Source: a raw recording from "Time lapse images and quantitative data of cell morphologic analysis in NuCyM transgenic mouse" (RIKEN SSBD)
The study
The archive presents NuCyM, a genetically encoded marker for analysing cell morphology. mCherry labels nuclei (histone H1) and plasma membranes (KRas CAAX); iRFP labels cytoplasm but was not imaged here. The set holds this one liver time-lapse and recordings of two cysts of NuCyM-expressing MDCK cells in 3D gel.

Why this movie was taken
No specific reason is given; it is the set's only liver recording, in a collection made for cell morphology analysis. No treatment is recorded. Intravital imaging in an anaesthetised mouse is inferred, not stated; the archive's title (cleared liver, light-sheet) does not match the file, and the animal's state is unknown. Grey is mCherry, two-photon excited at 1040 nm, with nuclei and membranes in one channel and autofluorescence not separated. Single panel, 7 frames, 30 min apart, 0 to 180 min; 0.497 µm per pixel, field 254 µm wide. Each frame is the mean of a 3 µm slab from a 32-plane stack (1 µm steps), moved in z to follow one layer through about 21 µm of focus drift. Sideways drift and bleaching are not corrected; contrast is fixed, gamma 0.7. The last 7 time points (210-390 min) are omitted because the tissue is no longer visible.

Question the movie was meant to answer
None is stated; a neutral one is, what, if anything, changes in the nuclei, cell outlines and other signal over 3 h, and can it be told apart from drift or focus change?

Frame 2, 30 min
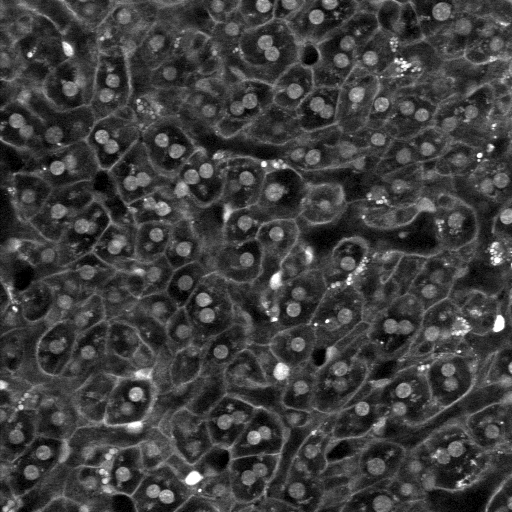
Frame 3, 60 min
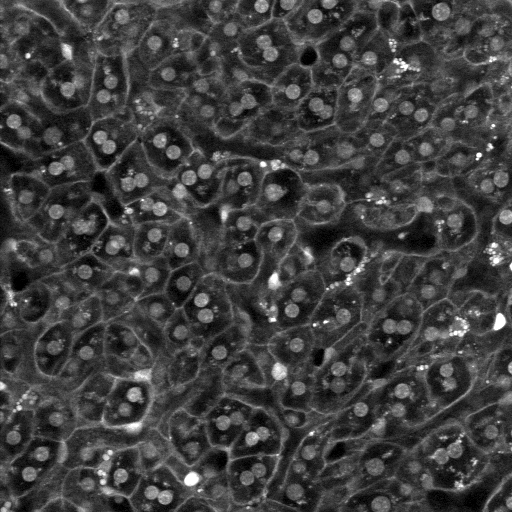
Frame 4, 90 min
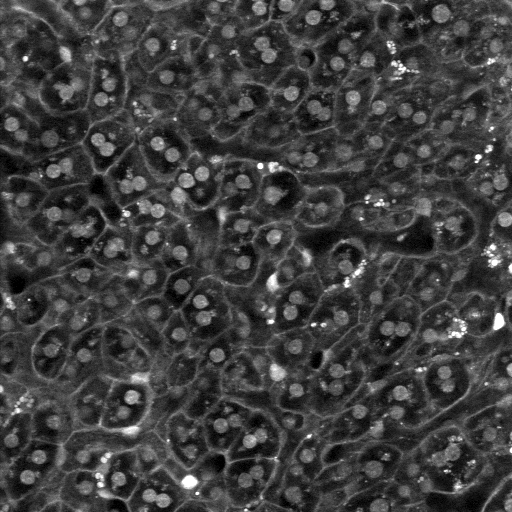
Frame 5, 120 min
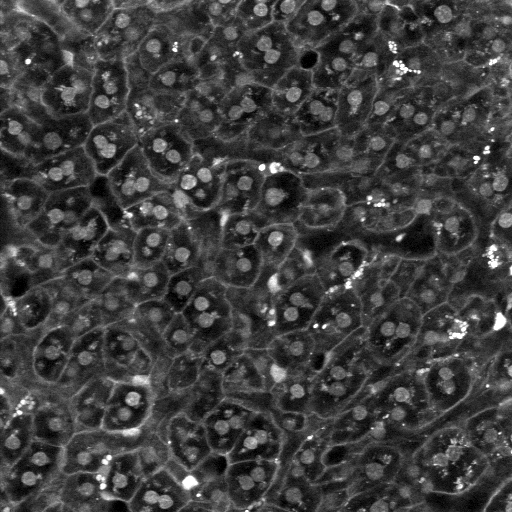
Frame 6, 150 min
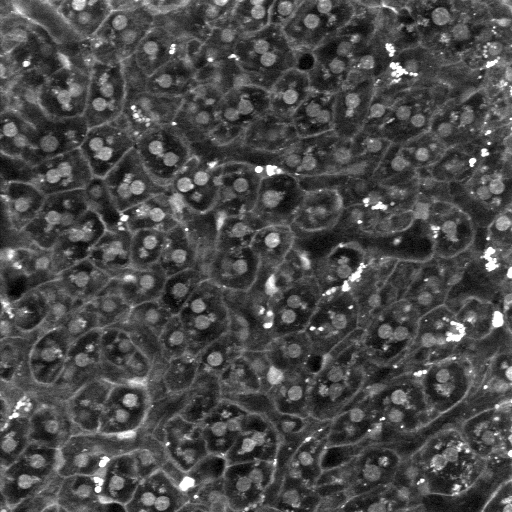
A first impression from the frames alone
Mottled membrane-like tufts grow against interphase nuclei over three hours. Frames: dim granular tufts enlarge in small steps beside the same nuclei. Most of these nuclei stay round with unchanged width, which argues against depth as the main cause. The notes estimate a roughly threefold rise in granule area near nuclei. Cell borders show no selective loss, so the source of the signal is open. Established: KRas CAAX anchors can leave the plasma membrane under metabolic stress, and mCherry persists in lysosomes. Inference: Golgi-endosomal recycling, autophagy or lysosome clustering may be responding to imaging, anaesthesia or poor perfusion. Growing autofluorescence is an alternative.

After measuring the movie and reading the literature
Grainy clumps build up beside liver nuclei
In one three-hour recording of mouse liver, grainy fluorescent clumps covered more of the area beside 84 of 110 followed nuclei at the end than at the start, mostly after 90 minutes, but the recording cannot show whether this is the marker protein moving or the tissue's own glow.

The tests that would say what these granules are could not be run: adjacent planes, an unlabelled mouse, a second colour and organelle markers are all missing. What follows is one field of one animal in unknown condition.

The growth itself is there, in narrower form than first described. With bright globules masked identically in every frame, granular area beside nuclei rose from 2.7% to 5.9% of the ring, up in 84 of 110 tracked nuclei and down in 25. Treating neighbouring nuclei as one unit, 58 clusters rose and 15 fell; masking every other nucleus-like disc left 84 of 109 up. But by 90 min there was no rise by this count (55 up, 49 down), and only 65 of 110 rose by more than 0.02. So it is a late, roughly two-fold change, not steady three-fold growth; three-fold appears only with globules included and a high threshold.

The frames are averages of a 3 µm slab, re-chosen in z to follow 21 µm of drift. The averaging is the same throughout and would not itself make a trend, but the slab choice could, if it slid towards granule-rich depths. Median nuclear radius and edge sharpness barely change, and 44 of 56 stable-radius nuclei rise. Against my reading, only 12 of 18 nuclei that grew in section rise, tuft area relates to radius in frame 6, and a simple model allows 0.5-1 µm of depth change. The omitted late time points cannot create the rise, but dropping them hides whether it continues. Displaced areas rise slightly, not significantly.

The source of the glow is untested. K-Ras normally passes through perinuclear recycling endosomes, and disturbed cells show it on endosomes, lysosomes and Golgi; the nearest paper I opened, PMC7272413, shows this with a drug over 48 h in cultured MDCK cells. It also uses an mCherry-CAAX as an ordinary endomembrane marker. mCherry persists in lysosomes. Bright globules, which may be autofluorescent, more than double over the same period in step with the tufts, so autofluorescence is as likely as marker movement. Borders do not dim, but the tufts hold too little signal for that to decide.

What is left as new is the setting and timing, in mouse liver within three hours. The record does not mention it and no source paper was found. Its plain use is a caution for long liver imaging with membrane markers; an unlabelled mouse imaged identically is the first test to do.

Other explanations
- Autofluorescence in lysosome- or lipofuscin-like granules, about 30%. For: bright globules grow 528 to 1240 µm², and their time course tracks the tufts (rho 0.96 over only 7 time points); two trending series will correlate, so this suggests but does not show a shared cause. Against: tufts are dimmer, lacy and beside nuclei, globules round and mostly at borders. This is appearance only.
- mCherry persisting in lysosomes, about 20%. For: mCherry derivatives persist there and can be cleaved off and stay fluorescent (PMC3931630). Against: no lysosome marker; not specific.
- Depth, tilt or slab choice, about 10-12%. For: 21 µm of drift was followed by re-choosing the slab; radii vary (SD 0.57 px); weaker rise where radius grew (12 of 18); frame-6 link to radius. Against: 44 of 56 stable-radius nuclei rise, 28 of 36 shrunk ones too; growth unrelated to radius change (rho -0.07).
- Gain or normalisation, about 3%. For: frames 6-7 are brighter and most growth is late. Against: the strict mean is already up in frame 5; the rise survives two normalisations; areas away from nuclei stay near 0.10.
- Partner nuclei coming into view. Tested: masking every nucleus-like disc from any frame leaves 84 of 109 up; not supported.
- Mitosis or nuclear break-up: not seen by eye in the viewed areas; not counted.

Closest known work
- Nearest, PMC7272413 (opened, passages): avicin G moves K-RasG12V from plasma membrane to early and late endosomes, lysosomes, mitochondria, Golgi and ER in MDCK cells and enlarges LAMP1 vesicles. Same: a K-Ras-anchored label on internal membranes. Differs: drug, 48 h, cultured cells, oncogenic K-Ras, organelle markers. It also uses an mCherry-CAAX as a generic endomembrane marker, so internal mCherry-CAAX can be ordinary, depending on construct.
- PMC6709719 (opened, passages): ORP5/ORP8 loss lowers membrane phosphatidylserine and sends KRAS to endomembranes; genetic, cell lines.
- PMC8244928 (opened, review passages): perinuclear trapping on recycling endosomes; mechanism only.
- PMC3931630 (opened, passages): mCherry persistence in lysosomes.
- What is left as new: only the setting and time course, i.e. granules growing beside nuclei in imaged mouse liver within about 3 h. Searches on liver granules, laser-induced granules and membrane reporters in hepatocytes returned no match in titles or openings; none of those papers was opened.

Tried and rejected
- Per-frame masking of bright objects by distance from nuclei gave only a 1.5-fold rise close to nuclei; its mask grows with time and removes bright tufts, so a static mask was used instead. It is the smallest estimate.
- Tuft excess as a share of total signal rose 0.0235 to 0.0314 at frame 6, then fell to 0.0291, against continuous growth; same mask bias.
- Steady growth from frame 2 was dropped: frame 4 against 1 is 55 up, 49 down.
- My earlier statement that displaced areas were flat was softened: they rise slightly, not significantly.
- Border dimming as a test of transfer: too insensitive.
- Final AMPK/K-Ras search gave nothing relevant; the metabolic-stress link is untested.

